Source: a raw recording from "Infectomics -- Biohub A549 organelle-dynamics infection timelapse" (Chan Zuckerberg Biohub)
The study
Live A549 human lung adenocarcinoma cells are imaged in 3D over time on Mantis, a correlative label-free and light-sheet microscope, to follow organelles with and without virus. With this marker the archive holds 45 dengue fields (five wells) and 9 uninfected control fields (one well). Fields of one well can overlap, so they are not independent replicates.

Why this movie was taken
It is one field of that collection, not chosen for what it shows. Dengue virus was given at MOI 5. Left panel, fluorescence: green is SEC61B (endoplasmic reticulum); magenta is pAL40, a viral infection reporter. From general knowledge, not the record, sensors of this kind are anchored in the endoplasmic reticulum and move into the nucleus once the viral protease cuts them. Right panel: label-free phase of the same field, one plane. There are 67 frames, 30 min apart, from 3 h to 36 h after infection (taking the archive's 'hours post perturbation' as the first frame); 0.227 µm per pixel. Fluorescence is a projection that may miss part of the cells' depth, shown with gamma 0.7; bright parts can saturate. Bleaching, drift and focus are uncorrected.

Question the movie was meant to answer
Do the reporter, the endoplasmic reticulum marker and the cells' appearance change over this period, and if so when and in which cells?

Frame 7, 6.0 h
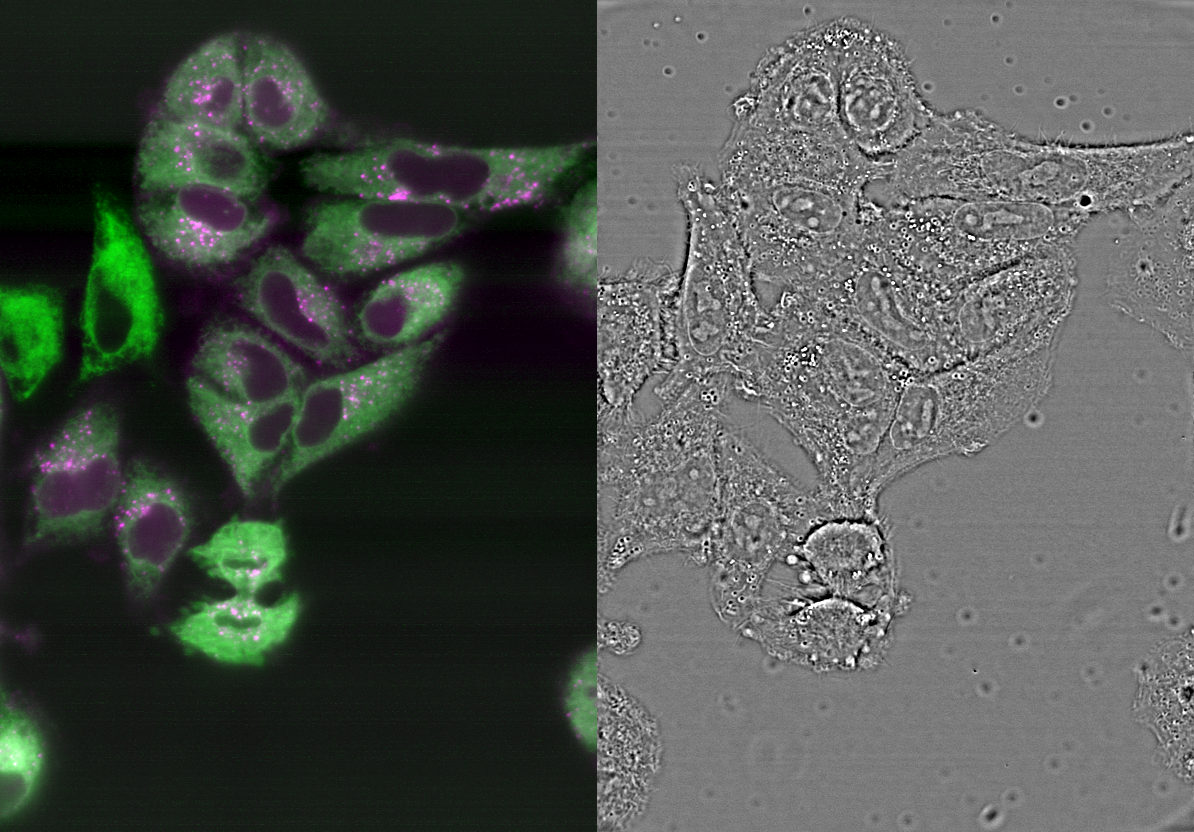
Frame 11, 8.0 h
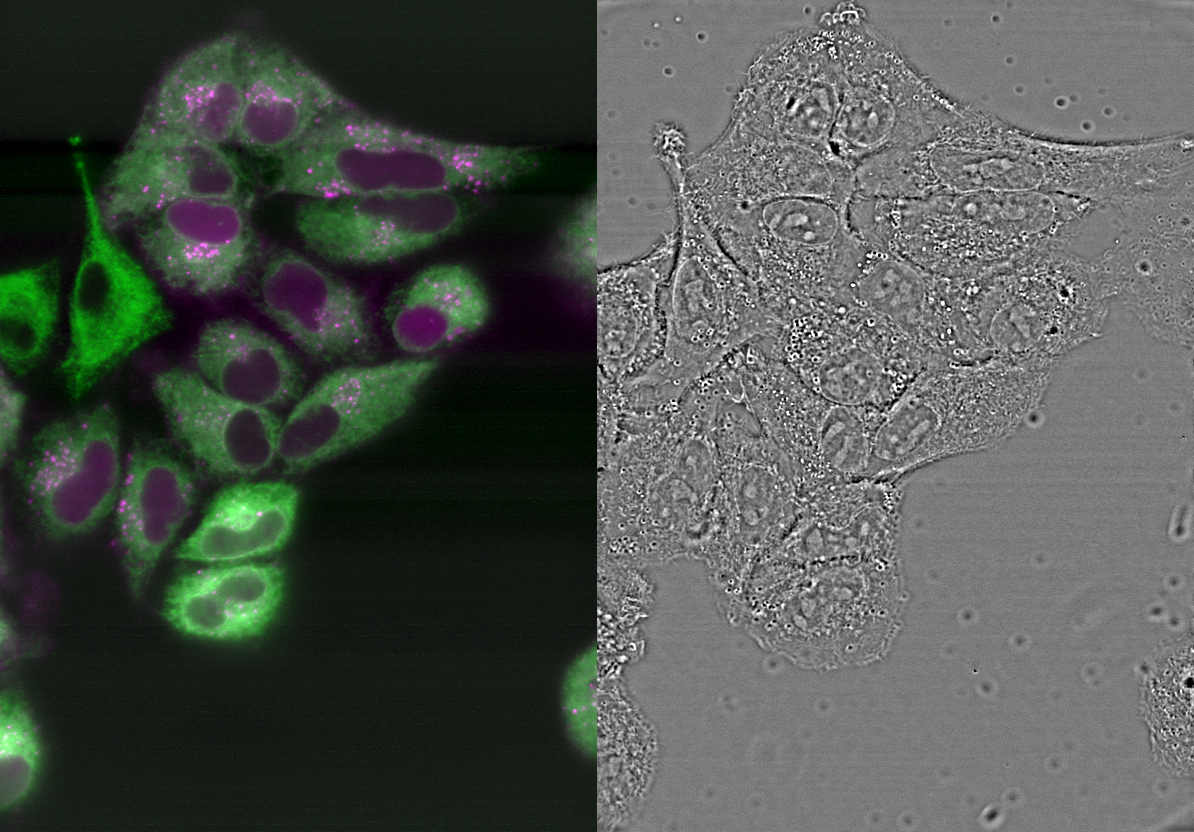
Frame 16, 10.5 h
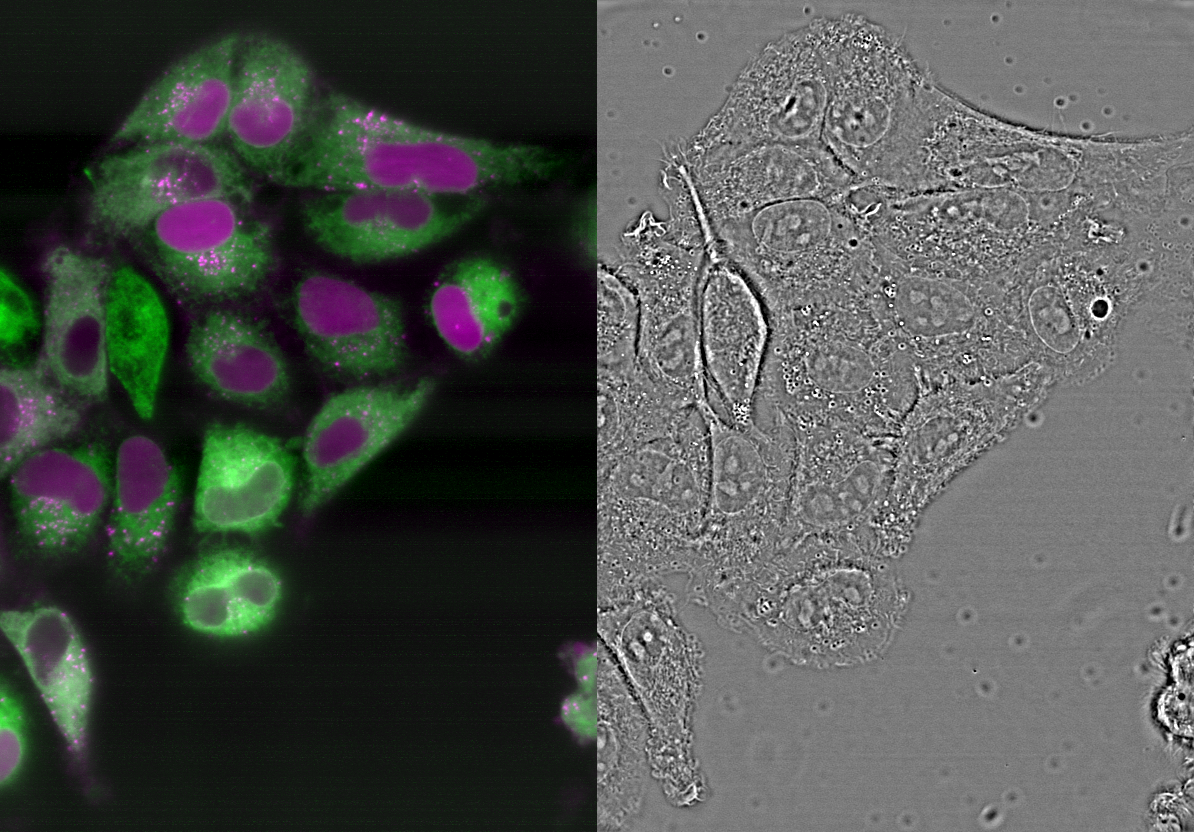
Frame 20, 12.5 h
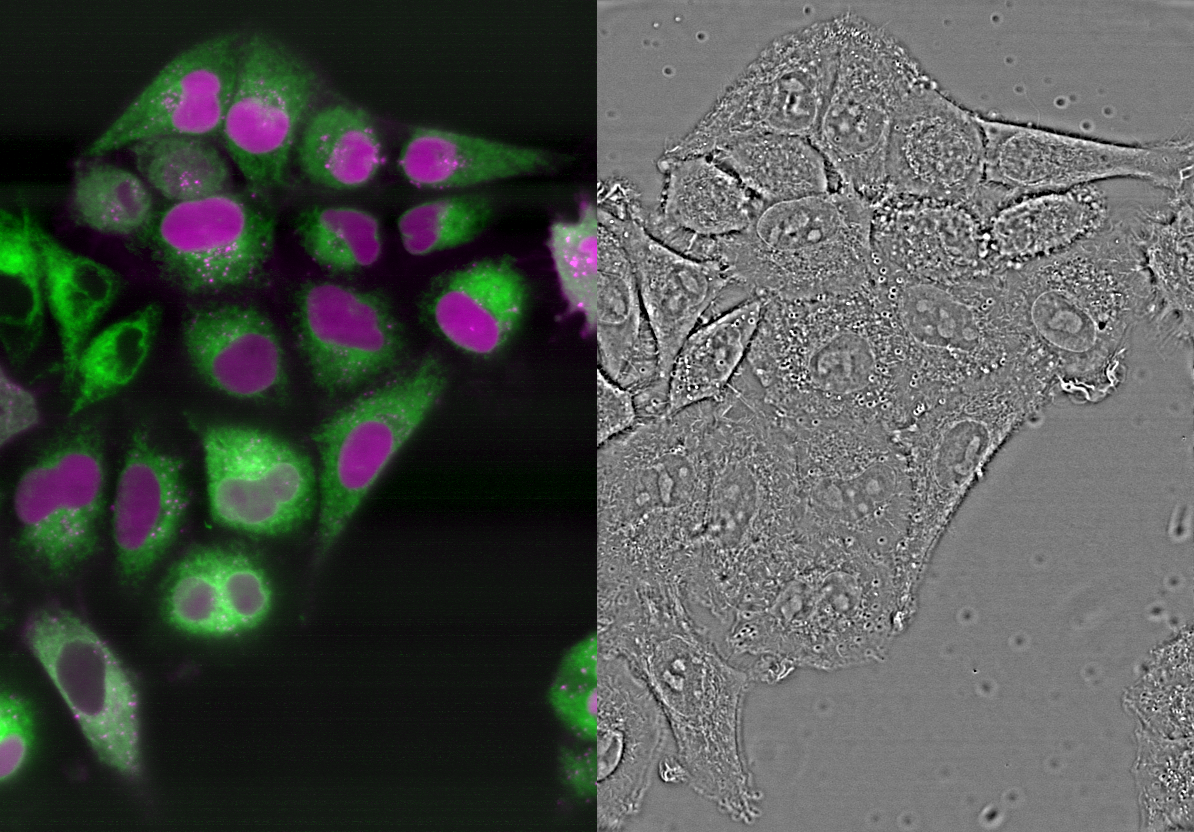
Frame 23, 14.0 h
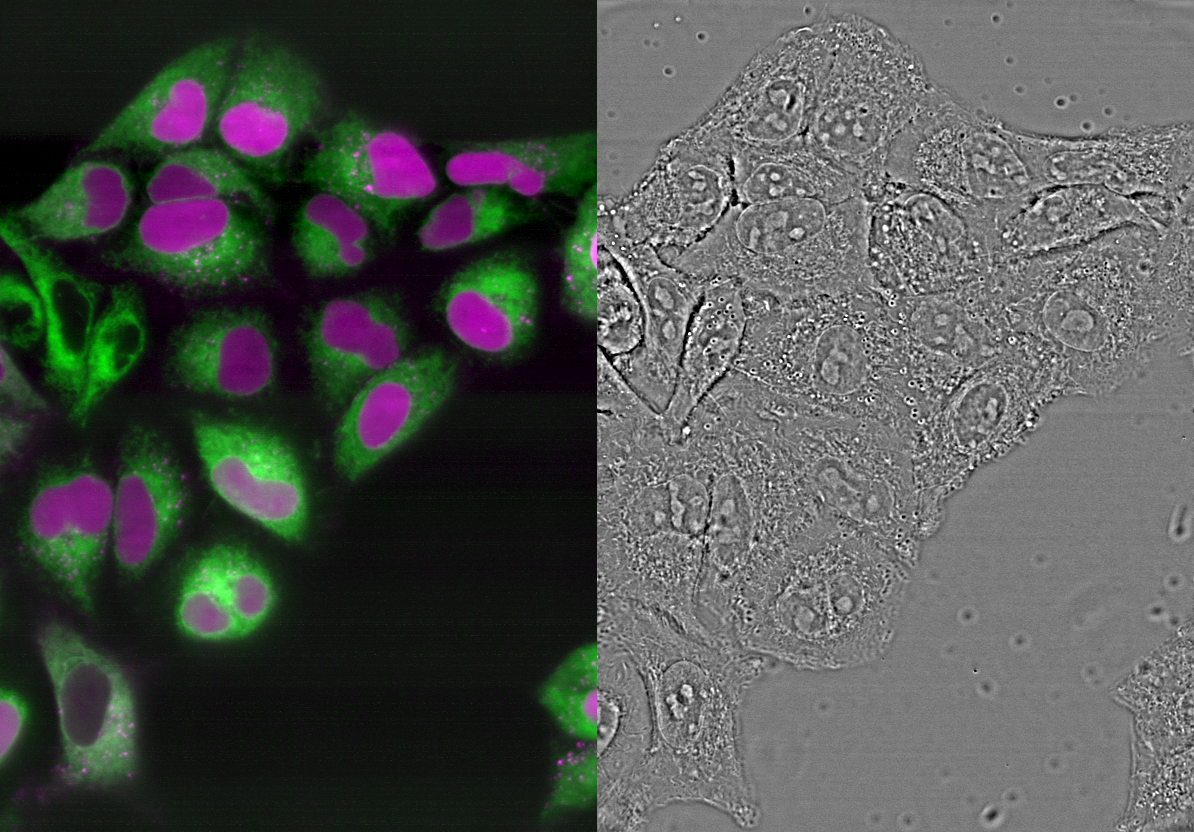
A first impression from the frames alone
Two of the three dim-nucleus cells that die appear to be sisters, so the link between dim reporter and death may be inherited. Seen in frames: following the daughters of the 3.5 h division leads to the upper-cluster cell that fragments at 27-27.5 h and the central cell that fragments at 33 h. The mother already had weak SEC61B at 3 h. Both daughters gain nuclear pAL40 by about 10.5 h, then become clearly dimmer than their neighbours by 18-23 h, well before death. Inference: the notes counted these as independent cells, but a shared inherited state could explain both the dim reporter and the death. Such a state could be low translation or ER capacity, or a heavy early infection received by the mother. The sample is then two lineages rather than three cells, and the order to test is early reporter gain, premature fading, then death.

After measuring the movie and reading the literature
Two dying dim infected cells were sisters
In this dengue movie two of the three faint-reporter cells that died were daughters of one already faint cell, but in the three wells where I traced pairs only 3 of 8 sister pairs with a death lost both cells, so inherited death is not shown.

The pedigree is right. A cell in the middle of the cluster, dim in most places sampled at 3 h, divides in frame 2. Both daughters can be followed: one fragments at 27-27.5 h, the other at 33 h. Their nuclear reporter stops rising by about 15 h at a low level and then declines, while tracked survivors peak at 19-30.5 h. So two of the three dim deaths are one lineage and should not be counted as independent. 'Early gain' is not special: brighter survivors gain as early or earlier.

That the tendency to die is inherited is not shown. The test that would decide it, sister death times against reporter-matched unrelated neighbours over all fields, was not run; I traced pairs in three of the 54 fields. What I could count is mixed. In this movie one of three sister pairs with a death lost both cells. The third dim cell's sister began at the same reporter level, became brighter and lived, and a neighbouring pair lost one moderately bright daughter at 16.5 h. In B4 one dim pair died at 29.5 and 31.5 h, but a second pair lost only its brighter daughter. In B2 one pair with lobed nuclei died and two pairs lost one cell each. Altogether 3 of 8 pairs are concordant. With hand-counted pairs in this movie and B4, two or more concordant pairs would arise by chance with P of 0.07-0.08: suggestive only.

The proposed order, early gain, fading, death, also fails as a rule. One B4 sister kept gaining reporter until shortly before death, and one cell here faded to a third of its peak and lived.

Better supported is that sisters share reporter level: over five pairs in this movie they differ less than under re-pairing (P=0.003 at frame 24, below 0.02 at the other three frames). The cause is untested; inherited construct dose or expression capacity is the plain guess, and shared position is not excluded. Lobed nuclei after late divisions suggest faulty mitosis as another route to death, but many lobed daughters live.

The projection and bleaching make intensities approximate but cannot create the divisions or the fragments seen in phase. There is no source paper. The nearest paper opened, PMC6039982, already reports similar deaths in A549 sisters under a toxin; FlavER (PMC9640912) matches the reporter's onset. What remains is a dengue instance in few pairs and a caution: analyse these movies by lineage.

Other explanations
1. Shared inherited vulnerability (low expression or ER capacity, or heavy early dose in the mother) causing dimness and death, about 15%. For: A/B and the B4 pair. Against: 5 of 8 pairs discordant; the lower B4 sister did not fade before death (226 at frame 31, 362 at frame 53, 319 at frame 57), while the other fell 212 to 98; N2 faded 579 to 195 and lived; a heavy early dose predicts early gain, which was not special. Untested: translation, virus load.
2. Faulty late mitosis in reporter-positive cells kills some daughters: plausible for C, D2 and the concordant B2 pair, which have lobed or double nuclei. Against: many lobed daughters live, and A/B have smooth nuclei. A separate route for part of the deaths.
3. Chance for A/B concordance alone, about 15%: compatible with P=0.31.
4. Tracking error, under 3%.
5. Projection, shadow bands, bleaching or excerpting: see tried_and_rejected; under 5% for the dimness and lineage, larger for exact intensities.

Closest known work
Nearest opened: PMC6039982 (passages): A549 pedigrees under yessotoxin; sister cells tend to die by the same modality and share features. Same: cell line, pedigree approach, sister similarity in death. Different: toxin, no virus, no infection reporter.
PMC9640912 (opened, passages): FlavER dengue reporter with ER marker in U2OS; nuclear signal from about 8 h, rising over the 20-24 h filmed. Same: sensor design and onset. Different: passages read give no lineage, death or fading analysis.
PMC5180086 (not opened, abstract): Zika virus causes abnormal mitosis and apoptosis in neural progenitors.
PMC6303304 and PMC12469175 (not opened, abstracts): sister correlations under chemotherapy; inheritable states in drug persistence.
Left as new: only that sister similarity in reporter level (5 pairs, one movie), and some paired deaths (3 of 8 pairs), occur in dengue-infected A549 cells. Searches were few.

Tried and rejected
Tracking error: rejected by near-full-rate views. Fading as a necessary step: rejected by the lower B4 sister. Fading as sufficient: rejected by N2. 'Only dim cells die': rejected by D2 and a bright B4 cell.
Could the data handling produce it? The projection may miss depth and could change the apparent brightness of thick or rounded cells, so intensities are approximate; it cannot create the division, or the fragments seen in both fluorescence and phase. Dark horizontal bands exist, but bright N1 lies in about the same rows as A/B. Uncorrected bleaching or gain drift contributes to the common late fall (and to the drop after frame 61), but not to different peak times in one field. All 67 frames were used and no near-duplicate was flagged. Gamma was undone.
Limits: ring SEC61B values were noisy and not used. Before about frame 18 crowded nuclei merge in the segmentation. Several B4 automatic tracks jumped; only the two dim sisters, checked by eye, are quoted. Pair counts are by hand and some cells leave view early. The earlier pooled range (3 of 7 pairs, guessed N) is replaced by main and B4 counts; B2 total pairs were not counted.

